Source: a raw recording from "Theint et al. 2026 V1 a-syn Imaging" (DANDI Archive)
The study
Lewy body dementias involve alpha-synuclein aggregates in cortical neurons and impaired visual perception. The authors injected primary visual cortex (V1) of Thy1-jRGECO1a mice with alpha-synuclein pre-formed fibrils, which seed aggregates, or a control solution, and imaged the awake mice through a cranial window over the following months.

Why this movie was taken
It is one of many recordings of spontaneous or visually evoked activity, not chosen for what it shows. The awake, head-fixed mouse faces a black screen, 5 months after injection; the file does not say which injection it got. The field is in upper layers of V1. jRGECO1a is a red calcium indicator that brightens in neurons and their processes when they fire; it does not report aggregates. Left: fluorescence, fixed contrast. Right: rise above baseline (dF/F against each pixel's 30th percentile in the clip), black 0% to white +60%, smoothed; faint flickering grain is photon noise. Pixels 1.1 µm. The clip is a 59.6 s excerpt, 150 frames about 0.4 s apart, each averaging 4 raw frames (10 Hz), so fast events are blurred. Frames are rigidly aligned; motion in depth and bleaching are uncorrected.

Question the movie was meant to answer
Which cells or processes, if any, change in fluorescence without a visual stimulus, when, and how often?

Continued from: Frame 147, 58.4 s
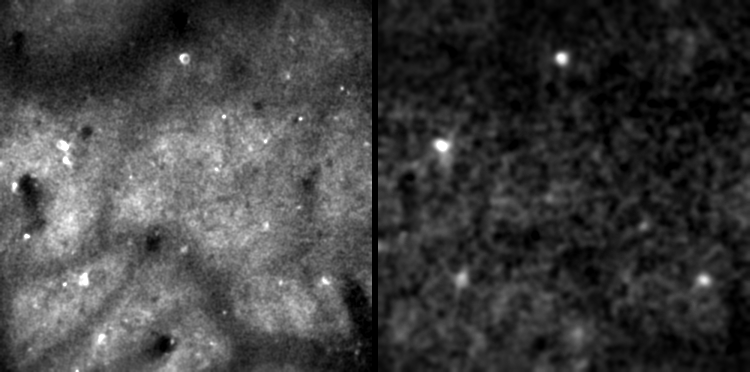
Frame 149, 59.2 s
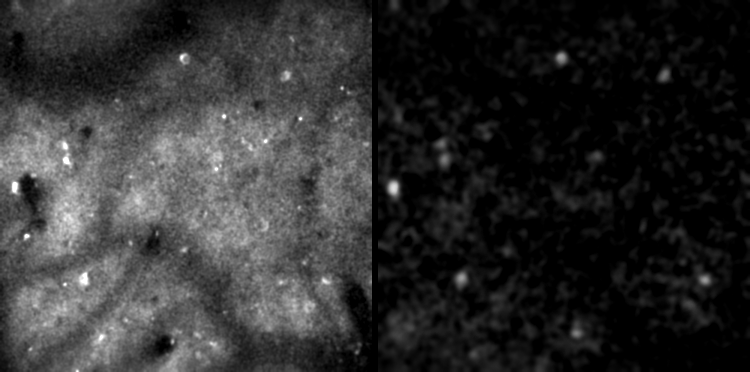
The shared episode is ending, but several participants are still active. The upper ring-shaped cell's jRGECO1a signal steps down from about 45% above its surround to 31% at 59.2 s, while the lower-left body and the wedge-shaped body near the lower-right gap hold at about 26% as neuropil falls back to its usual level. With a sensor that decays in a few tenths of a second, signals this persistent suggest that spikes continue. The cluster's upper body drops faster, while its lower neighbour brightens at 58.8 s, one sample late, perhaps a later spike burst in an adjacent cell.

The body beside the left vessel-like hole starts its own bout: about 10% at 58.8 s, then 27%, its strongest so far, against falling neuropil. Its profile broadens as it brightens, as in its earlier bouts. The second ring-shaped cell is also active at 58.8 to 59.2 s, for once together with the first, so the two are not strictly exclusive. A body beside the lower vessel-like hole is raised as well.

Fine structure is slightly displaced over these samples, so a small brain movement, perhaps with a change in arousal, may accompany the episode. It cannot explain cells that rise and fall at different times.

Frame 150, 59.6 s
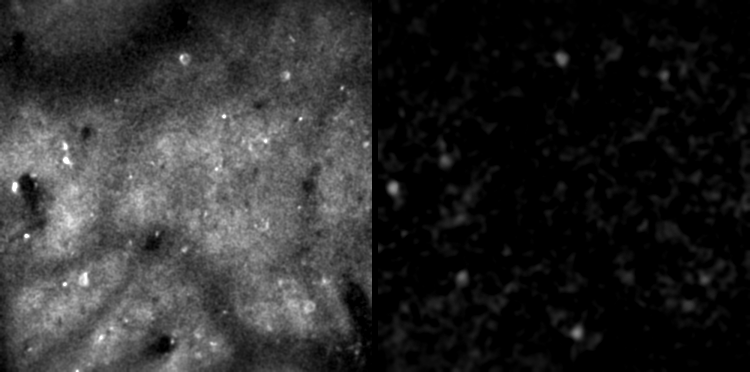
The small-group episode is nearly over, with calcium clearing at different rates in different cells. The upper ring-shaped cell is still about 27% above its surround and the lower-left body about 20%, both against neuropil that has sunk slightly below its usual level, so a few spikes probably continue. The wedge-shaped body near the lower-right gap falls by about half, the cluster's upper body is nearly at baseline, and its lower neighbour and the second ring are fading.

The body beside the left vessel-like hole loses part of its signal but remains one of the brightest, about 23% above its surround, so its bout has lasted at least two samples. A small body beside the vessel-like hole in the lower field rises to a similar level.

Across the minute, a few scattered cells fire repeatedly without a stimulus, and the upper ring-shaped cell, the cluster's upper body and the wedge-shaped body do so largely together. Neuropil rises and falls as a whole around them, most strongly near 11 s. Small brain movements remain, but fixed bright spots show that the focal plane holds well, so most of this probably reflects calcium.

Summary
Excitatory neurons in V1 carry jRGECO1a, which brightens as spikes admit calcium and dims within a few tenths of a second as cells clear it. Without a visual stimulus, about a dozen scattered bodies brighten for one sample to a few seconds. The upper ring-shaped cell is the most active, with about 14 bouts, the largest at 50.0, 55.2 and 58.4 s (about 45% above its surround). The cluster's upper body, roughly 160 µm away, rises with it throughout, and so, less tightly, does a wedge-shaped body near the lower-right gap. A separate ring-shaped soma in the lower right fires strongly near 12.8 and 22.4 s, the right-edge cell near 16.4, 38.8 and 45.2 s, and the body beside the left vessel-like hole from 43.6 to 46.4 s and at 59.2 s. Neuropil also rises and falls across the field: it is about 6 to 12% up from 9.6 to 11.6 s, 7% up at 25.6 and 58.4 s, and 4 to 7% down in brief dips such as 7.2, 29.2, 36.4 and 49.2 s. Fixed bright spots hardly change in these dips, so they probably reflect neuropil calcium rather than a change of focus or laser power. Small brain movements remain, mainly near 9 to 13 s and after 57 s.

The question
The movie largely answers it. Cell bodies and neuropil both change without a stimulus. Counting rises of at least 14% above the surround, the upper ring has about 14 bouts in the minute, the second ring up to 18, many of one sample, the lower-right ring-shaped soma about 10 and the right-edge cell about 7. The upper ring is raised at 0.0 and 59.6 s but nearly dark at 13.2 s; the lower-right soma is bright at 13.2 s while neuropil is low; a diffuse central body is raised at 36.8 s; at 48.8 s almost everything is low. Neuropil has one sustained field-wide rise, near 9.6 to 11.6 s, and several brief or regional ones. Sampling at 0.4 s merges close bursts, so these are counts of bouts, not spikes. The movie does not show what triggers them, or whether seeded alpha-synuclein plays a part.

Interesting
First, the upper ring-shaped cell and the cluster's upper body are strongly coupled (correlation 0.82 over the minute, against at most about 0.25 when one trace is shifted in time). In other awake V1 recordings, trial-to-trial correlations between cells averaged about 0.05 [PMC5519560], though spontaneous ensembles of co-active neurons are known in upper V1 [PMC8376248]. Shared input is likely. Fixed bright spots predict under a fifth of either trace, so movement may contribute a little; faster, multi-plane imaging would settle it.

Second, several bodies seem to swell when active: a slim bright core gains a broader profile or a small ring. Cytoplasm filling with calcium around an inclusion explains this, and jRGECO1a is known to accumulate in lysosomes as bright, unresponsive spots [PMC4846379, PMC6181368]. Autofluorescent deposits are an alternative; a calcium-insensitive second label or histology would distinguish them.

Third, neuropil fluctuations are mostly shared but sometimes regional: at 38.8 s the upper field is 9% up while the lower field has fallen slightly. Coherent neuropil signals in quiet wakefulness are known from V1 [PMC5519560] and may track shared input. Arousal, movement or blood flow could drive them here; pupil, treadmill and vessel-diameter recordings would test this.

